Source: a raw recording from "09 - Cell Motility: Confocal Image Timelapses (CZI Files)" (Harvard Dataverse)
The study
Live cells carrying a constitutive red reporter were imaged hourly in hydrogels (3D culture inferred) under three conditions: Control, Stiff and CondMed (inferred: untreated, gel stiffening, conditioned medium). Each had three gels and three fields per gel, in four sessions. Species, cell type and gel composition are not stated.

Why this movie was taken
It is one of many raw recordings made for cell tracking, not chosen for any event. It shows Stiff, gel 3, field 1. Left (grey): red reporter, maximum projection of 27 confocal planes (nominal step 5.67 µm), so depth is lost. Right: the same signal in red over brightfield (grey, middle plane only), which the authors used to track gel drift. There are 10 frames, 1 h apart, labelled hours 15-24; hour 0 and treatment timing are unknown. The field is 639 µm wide, 1.07 µm/pixel. Fluorescence was smoothed, and the brightest parts saturate. Drift in xy and focus is uncorrected: motion shared by the whole field is gel or stage drift, and cells may brighten or fade by moving into or out of the imaged depth. Lack of red does not mean lack of reporter. Large round outlines in brightfield are unidentified.

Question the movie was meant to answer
Do individual cells move or change shape in this gel over 9 h, once motion shared by the whole field is discounted?

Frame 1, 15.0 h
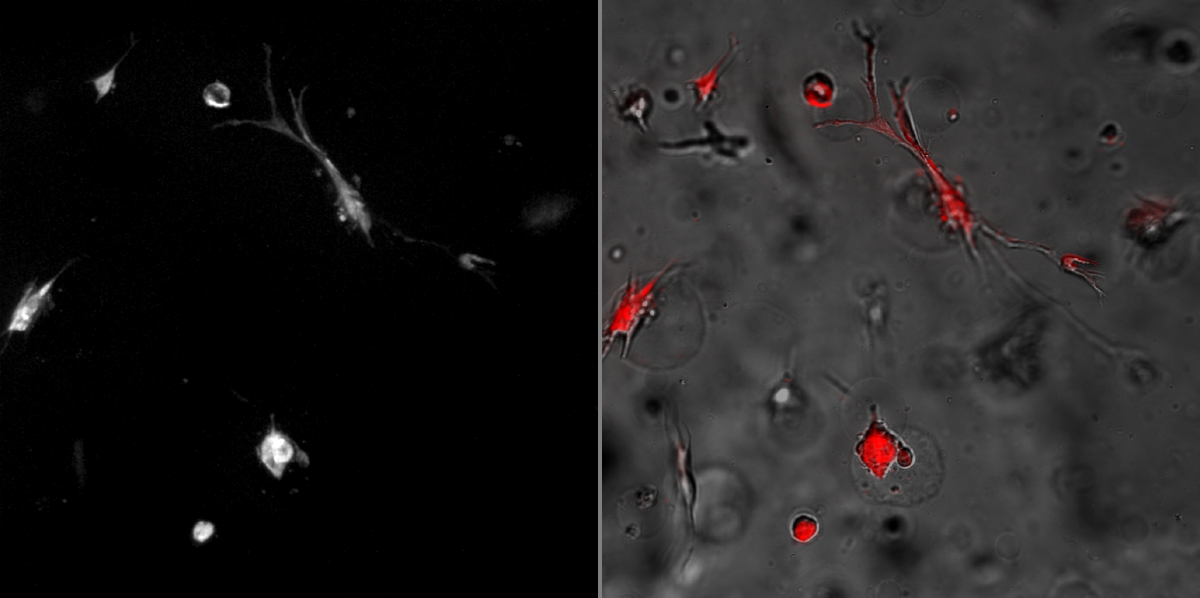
These are single reporter-expressing cells spread through a hydrogel, probably surrounded by matrix on all sides. Elsewhere, mesenchymal-type cells in 3D gels push out actin- and microtubule-supported protrusions, grip the matrix through integrins and pull with actomyosin. To advance, the body must also squeeze through the mesh or have the matrix degraded or remodelled. A stiffer gel can offer firmer anchorage, yet a denser mesh may confine the cell. The hourly series asks whether cells in the Stiff gel move or only reshape, once shared gel drift is discounted.

At 15 h the cells are in very different states. The largest has a spindle-shaped body and a long trunk that splits into several branches, spanning roughly 240 µm, so it has already found or made room to extend. From its other end a thin process leads to a small forked structure, either its own tip or a second cell touching it. The cell at the left edge is elongated and spiky. A brighter, compact cell lower down has one short process and a side lobe, perhaps a bleb. Two cells are round and without processes: they may be unspread, dividing or dying, and one frame cannot decide. Long arms show past extension, not current migration.

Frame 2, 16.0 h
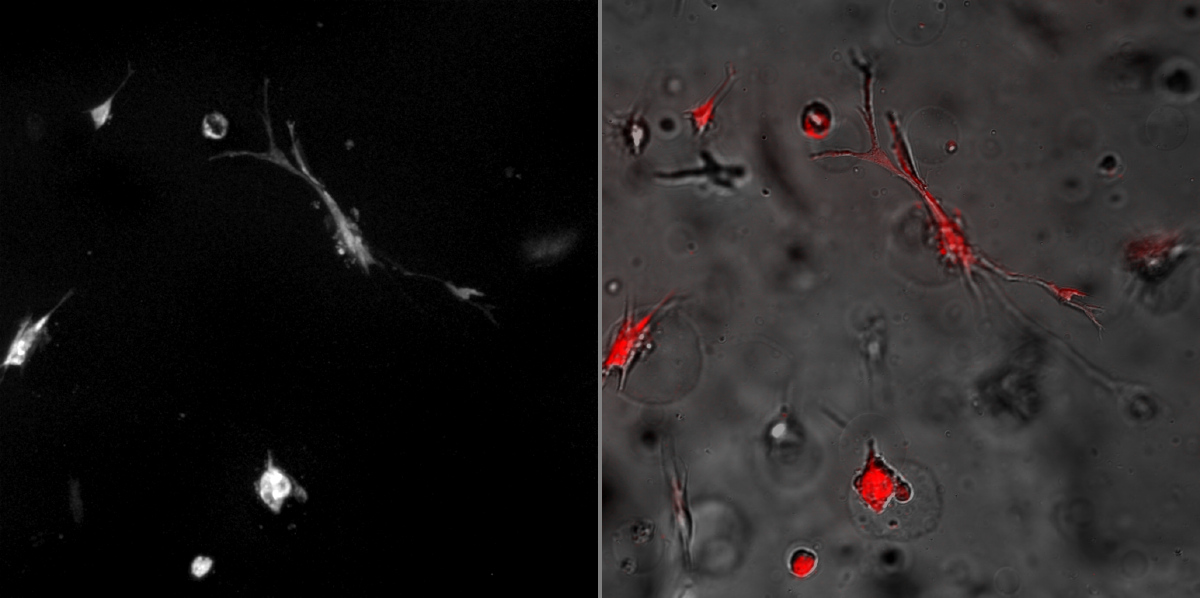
The cells remodel their tips this hour while their bodies stay anchored. Nearly everything in the field, including the round cells and the outlines in the gel, shifts together by about 35 µm, so this is gel or stage drift. With it discounted, no cell body clearly migrates.

The large cell keeps its trunk and main branches, but its shorter side branch, which ended in two prongs, now shows one, suggesting that a prong retracted or folded into its neighbour. At the far end of its thin process, the forked structure opens out from a compact claw into a flatter, more drawn-out shape, with its bright part slightly nearer the large cell. This is probably local actin remodelling and changing grip on the matrix; it does not settle whether the structure is a tip or a second cell.

The compact cell keeps its short process and side lobe. A bleb usually retracts within minutes, so the lobe is probably something more stable. Neither round cell spreads or divides.

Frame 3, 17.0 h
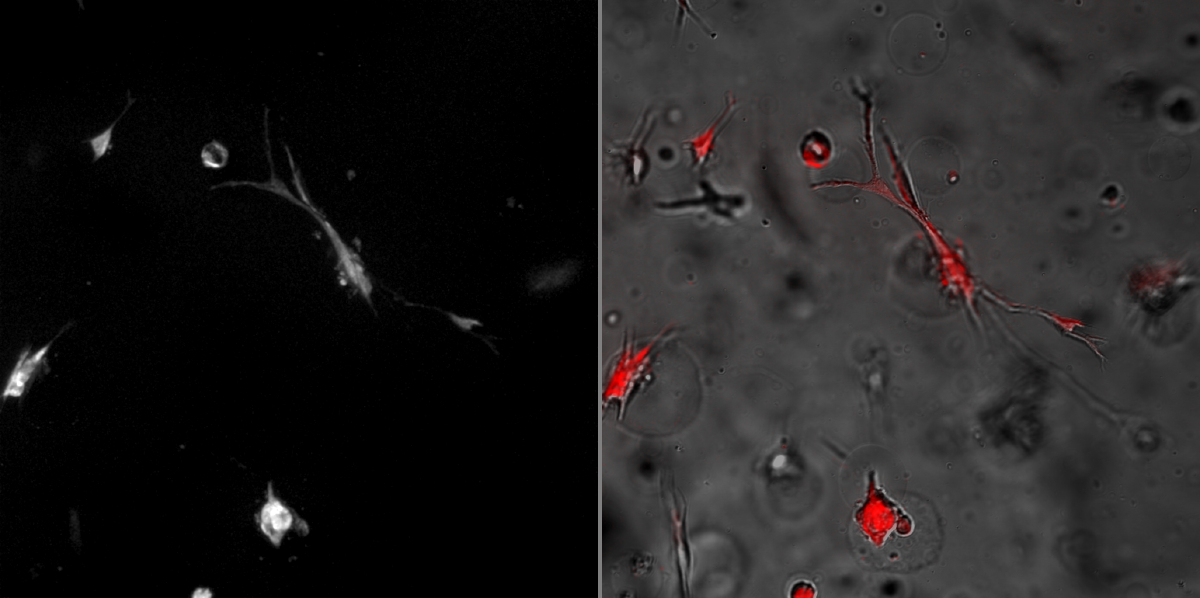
The large cell lengthens its short side branch while its body stays anchored. Relative to debris beside it, the surviving prong grows into a longer, thinner point, reaching roughly 5-10 µm farther in the reporter and about 20 µm farther in brightfield. Actin assembly probably pushes it out, although a tilt in depth may exaggerate the brightfield gain. The forked structure barely changes: its bright part holds its place and its upper prong ends about 4-5 µm shorter. The trunk and main branches persist, suggesting stable supports with more changeable tips.

The field drifts a further 30-35 µm, and its landmarks also spread apart, making the gel about 1.5% wider than at 15 h. Gel swelling therefore probably contributes. Small debris moves with the cells, so no body visibly migrates. The drift also carries the lower round cell partly out of view.

The left-edge cell and the compact cell keep their outlines, including the latter's lobe. A faint strand near the compact cell fluoresces as it already did at 15 h, so it is not new growth. The upper round cell has stayed round for three hourly frames without dividing, which makes ordinary mitosis less likely; an unspread or dying cell remains possible.

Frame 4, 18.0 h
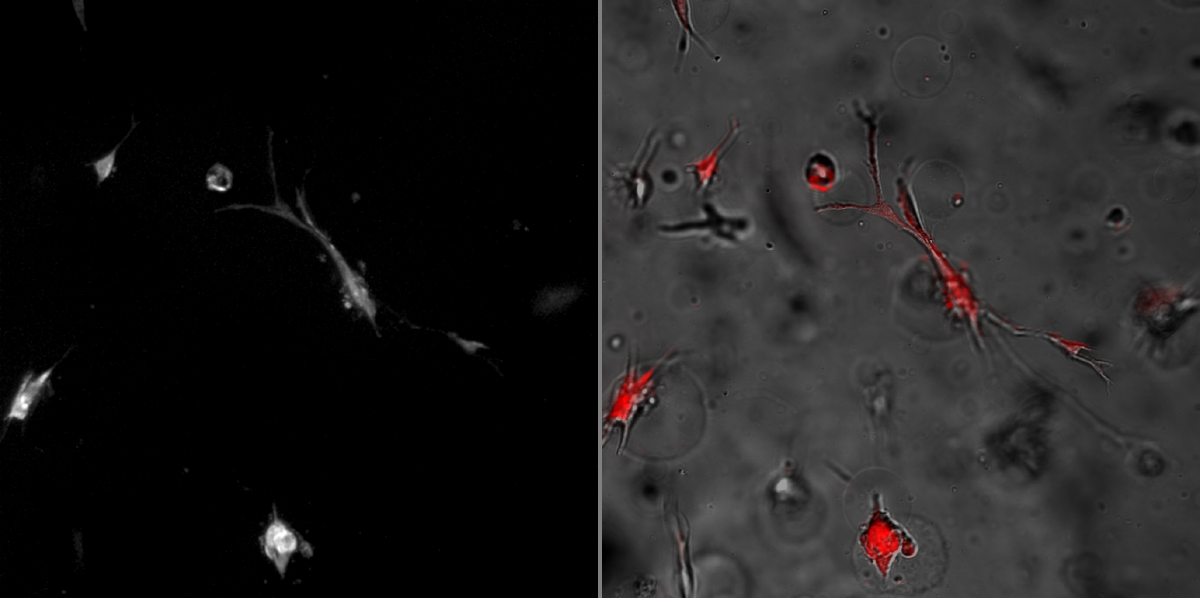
The large cell swaps one prong of its side branch for another while its body stays put. After a further shared drift of about 25 µm is discounted, no cell body clearly migrates.

The prong that had lengthened by 17 h is gone: the thick tip ends roughly 20-25 µm closer to the trunk in the reporter and about 35 µm closer in brightfield. A thin prong not seen an hour earlier now curves out on the other side by about 20-25 µm, close to the line of the second prong present at 15 h. Lost grip with actomyosin pulling on one side and actin assembly on the other could explain this, though a prong swinging in depth could contribute. The branch's base and the other two long arms persist, so remodelling remains local. The forked structure dims, but so does every cell in the field, and its tip does not advance.

The compact cell keeps its process and lobe, but draws its lower corner out into a sharper point about 8 µm longer in both views. The upper round cell stays unspread, its reporter still brightest along the same lower side as at 15 h, with a patchier interior. The left-edge cell's rear spikes and the spindle-shaped cell at the upper edge become more visible through drift, not growth.

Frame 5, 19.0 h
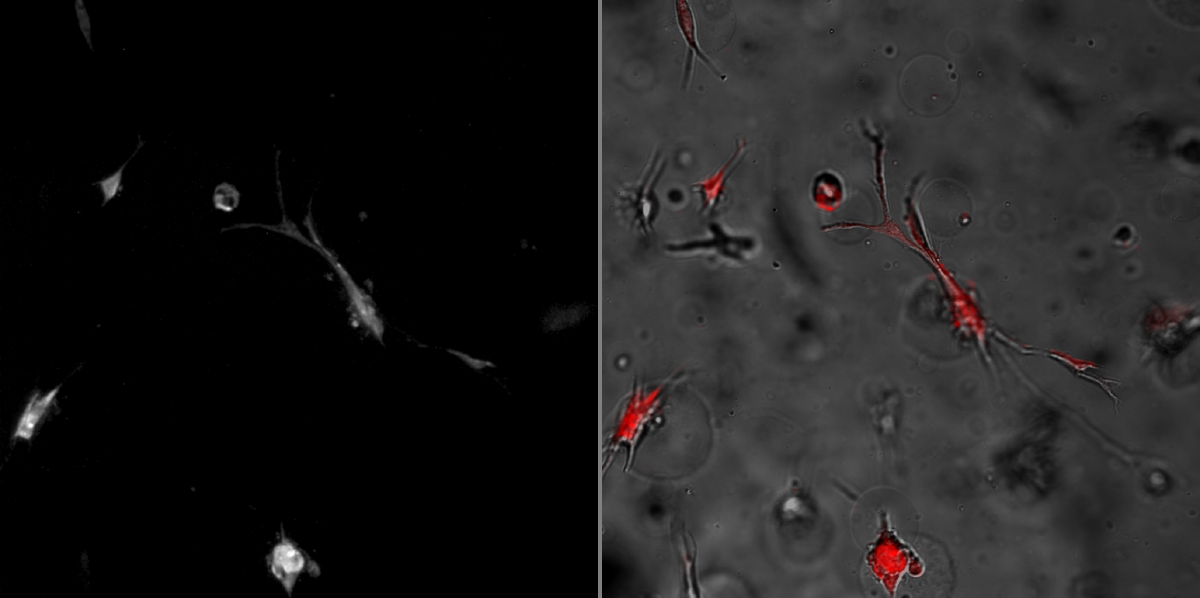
The cells mostly hold their shape and position this hour, as expected if their supports are stable and the gel grips or confines their bodies. Cells and nearby debris move together by about 22 µm, so this drift leaves no clear migration.

Again, the large cell's outer end changes. The forked structure becomes a flatter, drawn-out strip: its bright part spreads about 10 µm farther back along the thin process toward the large cell, while its tip does not advance. Since 15 h its rear edge has come about 25 µm closer to the large cell. That fits cytoplasm flowing, or a small cell body sliding, back along the process better than outward travel, though tilting could contribute. The short side branch does not regrow its thick tip, but its thin curved prong reaches perhaps 5-8 µm farther in brightfield. The other long arms persist.

The upper round cell remains unspread, with its reporter still brightest along the same lower side, so nothing suggests that it has turned. The compact cell keeps its process, its lobe and its newly pointed lower corner.

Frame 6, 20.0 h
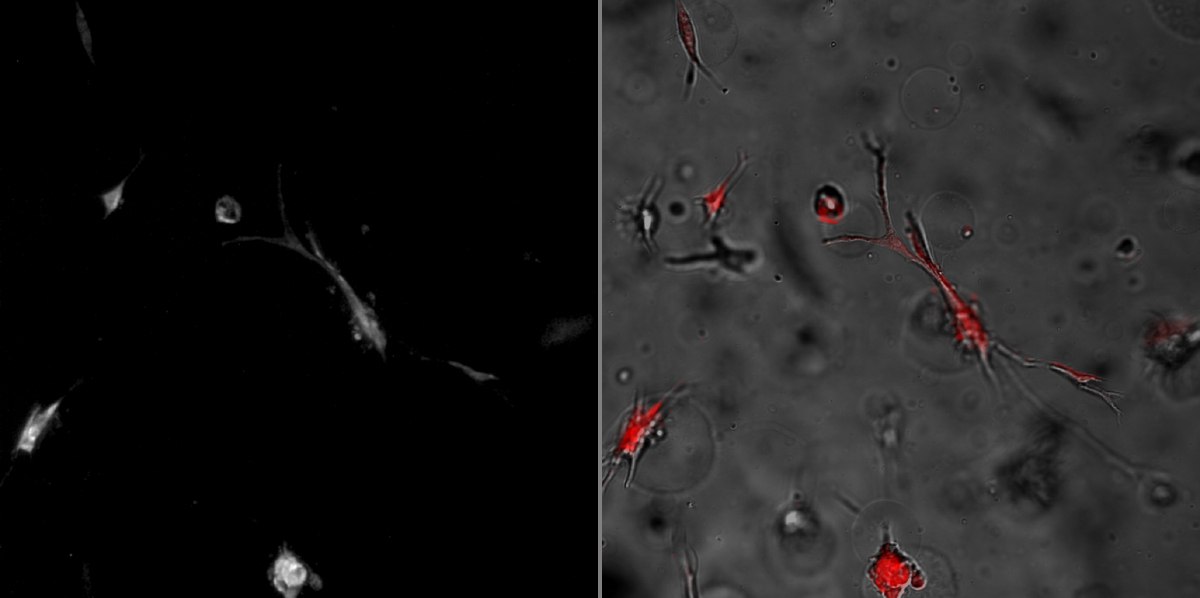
The large cell continues to withdraw its short side branch while its body stays anchored. Relative to nearby debris, which drifted about 14 µm with the rest of the field, the branch now ends roughly 20-25 µm closer to the trunk in the reporter and 30-35 µm closer in brightfield. The thin curved prong that appeared at 18 h has gone from both views, leaving a blunt stub. Loss of grip at the tip, followed by actomyosin pulling and actin disassembly, would probably explain this, though the tip could have swung out of the imaged plane in brightfield. Its loss from the depth-projected reporter as well favours real retraction over tilt. The two long arms and the forked structure hold their places, so the cell is pruning one branch rather than collapsing or advancing.

The left-edge cell keeps its outline and the compact cell its lobe. The compact cell's short process ends about 5 µm lower in the reporter and looks fainter in brightfield, perhaps beginning to withdraw, although fluorescence across the field is at its dimmest so far. The upper round cell stays unspread, its reporter brightest along the same lower side as before.

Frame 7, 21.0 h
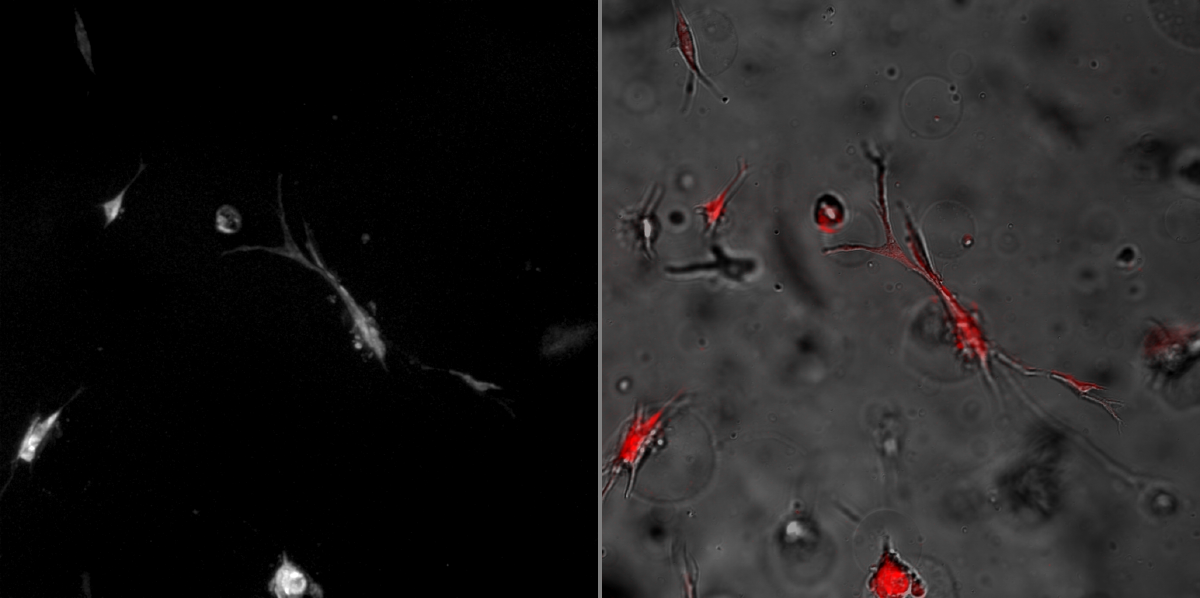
The large cell now re-extends the side branch it had been withdrawing. Discounting a shared drift of about 10 µm, its blunt stub has become a tapered point reaching roughly 10-15 µm farther in the reporter and 20-25 µm farther in brightfield. Probably actin polymerisation pushed out a new tip, perhaps along the track left by the prong that occupied this line until 17 h. Fluorescence is recorded more strongly across the whole field here, and a tip tilting back into the brightfield plane could exaggerate the gain. The branch thus both extends and retracts while the two long arms hold.

The forked structure stays a drawn-out strip: its rear edge does not move and its tip advances only about 3 µm. No cell body migrates relative to the gel. The compact cell's process stays about 5 µm short in the reporter despite the brighter field, so that shortening is probably real, although brightfield still shows an outline at its former length. The upper round cell remains unspread, but its reporter does not recover with the field and falls by about a quarter relative to the large cell. Leakage or slow deterioration could cause this, as could movement in depth. The left-edge cell keeps its shape.

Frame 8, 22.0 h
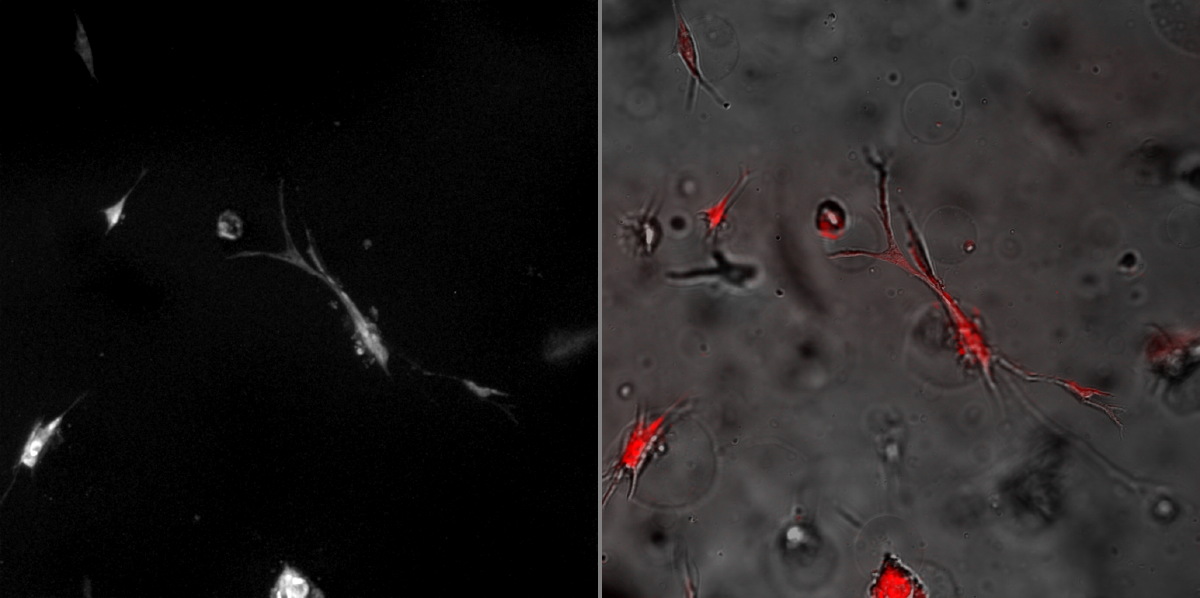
The large cell shifts its remodelling back to its outer end, and the compact cell begins to pull in its short process. The shared drift has slowed to about 6 µm, and no cell body moves clearly beyond it. The forked structure draws its bright part in by about 12 µm on the side facing the large cell, while its upper prong reaches roughly 5 µm farther in brightfield and slightly farther in the reporter. Its contents have thus shifted outward, probably with local actin assembly at the prong, though a tilt in depth could help reveal it. As its main outer branches hold, this looks like probing rather than a lasting advance.

The side branch keeps its tapered point and regained length, which supports real re-extension at 21 h over a passing focus effect. The compact cell's process ends about 10 µm lower in brightfield and 5 µm lower in the reporter. Lost grip and actomyosin pulling would probably explain that, because the rest of its visible outline stays sharp. The other two arms and the left-edge cell with its spikes persist; the small tapered cell near the round one looks slightly narrower. The round cell stays unspread, its reporter still uneven around darker interior spaces, possibly vacuoles or a nucleus that excludes the reporter.

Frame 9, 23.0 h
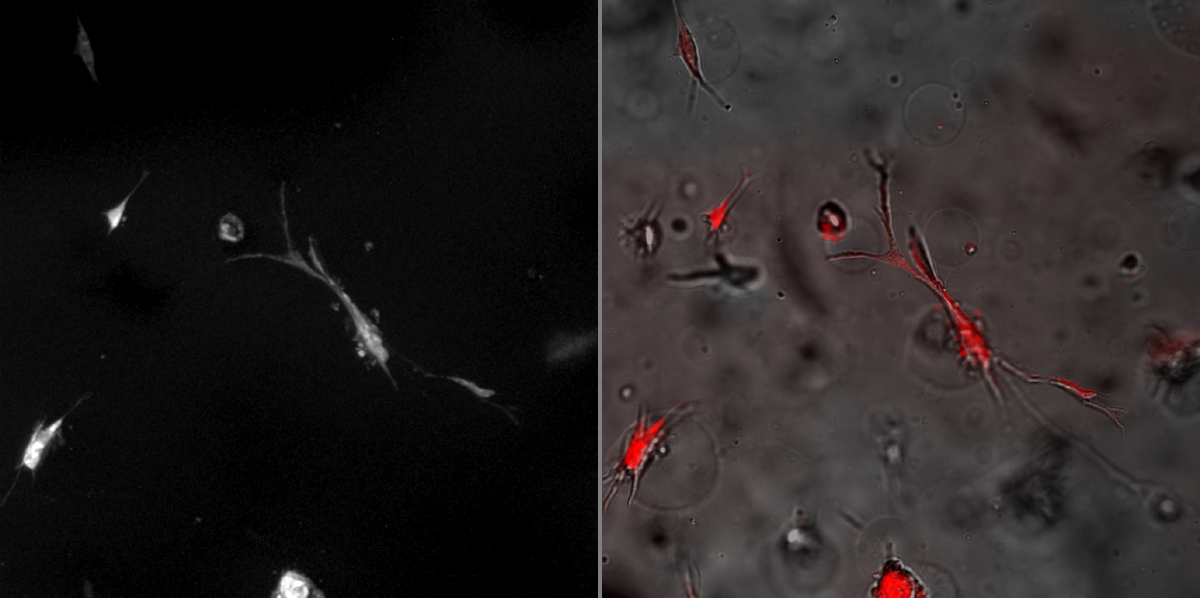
The large cell draws in both of its changeable ends this hour while its body stays anchored. Shared drift has fallen to about 2-3 µm, and no cell body moves beyond it. The side branch loses its tapered point and ends bluntly again, roughly 25 µm shorter in brightfield but only about 5 µm shorter in the reporter. The thin tip probably let go and was pulled back as its actin disassembled, although a tilt out of the brightfield plane may exaggerate the loss.

The forked structure gives up the reach its upper prong gained at 22 h, ending about 9 µm shorter, and its bright part spreads about 14 µm back toward the large cell, with the fine outer prongs still in place. Both gains were therefore temporary, which fits repeated probing without a lasting foothold.

The compact cell's short process no longer contains visible reporter. Brightfield shows only a faint, hollow outline where it stood, perhaps an empty track in the gel or a process too thin to show fluorescence.

The other two arms persist, and the left-edge cell and the small tapered cell keep their overall shapes. The round cell stays unspread with the same uneven reporter pattern, so it shows no clear new decline.

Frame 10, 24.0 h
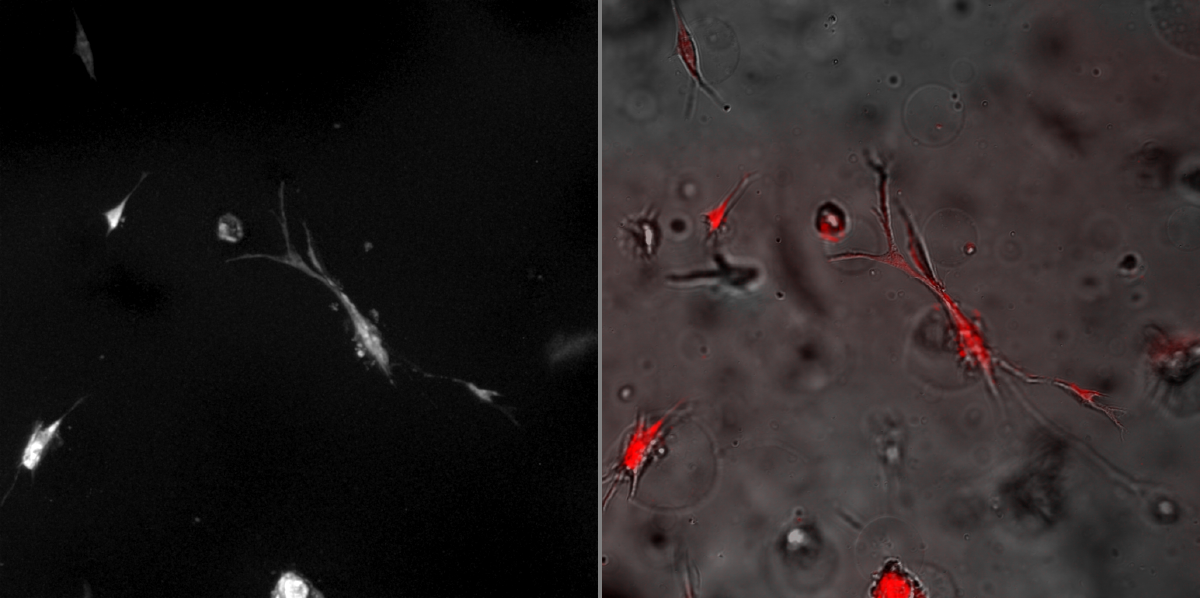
The large cell regrows its side branch and gathers in its outer end while its body stays anchored. Shared drift has almost stopped (about 1 µm), so the growth is not gel motion. The side branch turns from a blunt stub into a thin point, reaching roughly 15-20 µm farther in the reporter and 25-35 µm farther in brightfield. Actin polymerisation probably drives it, perhaps along a track already opened in the gel, although tilt may exaggerate the brightfield gain. The forked structure gathers from a strip into a shorter, two-pronged claw: its rear edge draws in by about 17 µm, while its upper prong advances only about 5 µm. Whether it is a tip or a second cell remains unresolved.

The compact cell's short process is now gone from both views, and the end that carried it is rounded, which supports real withdrawal.

Over these 9 h, cells reshape without visibly migrating: the large cell extends and retracts tips and the compact cell loses a process, while the long arms, the left-edge cell, the small tapered cell and the unspread round cell broadly hold. Firm grip or confinement by the gel could explain this, but one field cannot attribute it to stiffness.

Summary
The cells sit in a hydrogel and reshape without their bodies travelling. The large cell has a trunk and two long arms that hold for 9 h, probably as well-anchored supports. It also has two changeable ends. Its side branch has two prongs at 15 h and one at 16 h, which lengthens by 17 h. That prong withdraws at 18 h as a thin one appears on the other side; by 20 h only a blunt stub is left. The branch re-extends at 21 h, blunts at 23 h and is a thin point again at 24 h. The forked structure at the far end stretches back toward the large cell from 15 to 20 h, draws in at 22 h, stretches at 23 h and draws in at 24 h. Actin assembly, loss of grip and actomyosin pulling probably drive these changes, but none was labelled.

The compact cell sharpens its lower corner at 18 h and loses its short upper process between about 20 and 24 h. The left-edge cell and the small tapered cell keep their overall shapes, though the tapered cell ends about a fifth smaller in outline. The upper round cell never spreads or divides. Its reporter stays brightest along its lower and left sides and ends at about half its 15 h level relative to its neighbours, so slow deterioration remains possible. All cells dim to 20 h and then recover; other fields do the same, so that is an imaging effect.

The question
The movie answers largely. No cell body clearly migrates: cells, debris and gel outlines shift together by about 145 µm in total, fastest at 15-19 h and almost stopped by 24 h. With the gel's motion and stretch removed, the large, left-edge, tapered and round cells end within about 2-3 µm of where they began. Shape change is clear in the large cell's side branch and forked structure and in the compact cell's process and corner. The steps from 21 to 24 h are the strongest evidence because drift was then small.

Small movements, motion in depth and changes faster than an hour could be missed. The lower round cell and part of the compact cell left the field. In two Control fields the cell bodies also largely stayed in place, so this stillness cannot be attributed to stiffness.

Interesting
1. The gel itself expands. Landmarks spread apart by about 2.5%, mostly before 19 h. The same gel's second field expands by about 2% and drifts the opposite way, and fields in the other two Stiff gels also stretch, by up to 3-4% along one axis. Two Control fields shrink slightly (under 0.5%). Swelling is therefore a likely source of the drift. Confidence is high for expansion and moderate for a link to the Stiff treatment. Swelling alone can elongate cells in other hydrogels (PMC9036035), so it could confound stiffness. Beads tracked in cell-free gels of each condition would test it.

2. The side branch regrows roughly along its old line at 21 and 24 h, and the thin prong at 18 h follows the line of the second prong at 15 h. The cell may be reusing tracks it opened in the gel. Confidence is moderate for regrowth and low for a track. Imaging an actin marker every few minutes with labelled matrix, with and without protease inhibition, would test this.

3. The forked structure is brighter than the thin process joining it to the large cell, and its bright part slides back and forth by 10-25 µm while its fine outer prongs stay. It may be a second, small cell in contact, or a tip rich in cytoplasm. I cannot choose between them. A nuclear stain, a membrane label or photobleaching one side to test for reporter exchange would decide.

4. A branched, cell-like form near the small tapered cell shows no visible reporter and keeps its overall shape throughout. It is distinct in brightfield, so it probably lies within the imaged depth. It could be a cell with weak or silenced reporter, a dead cell or an empty track. Confidence is low; viability, nuclear and membrane stains would separate these.

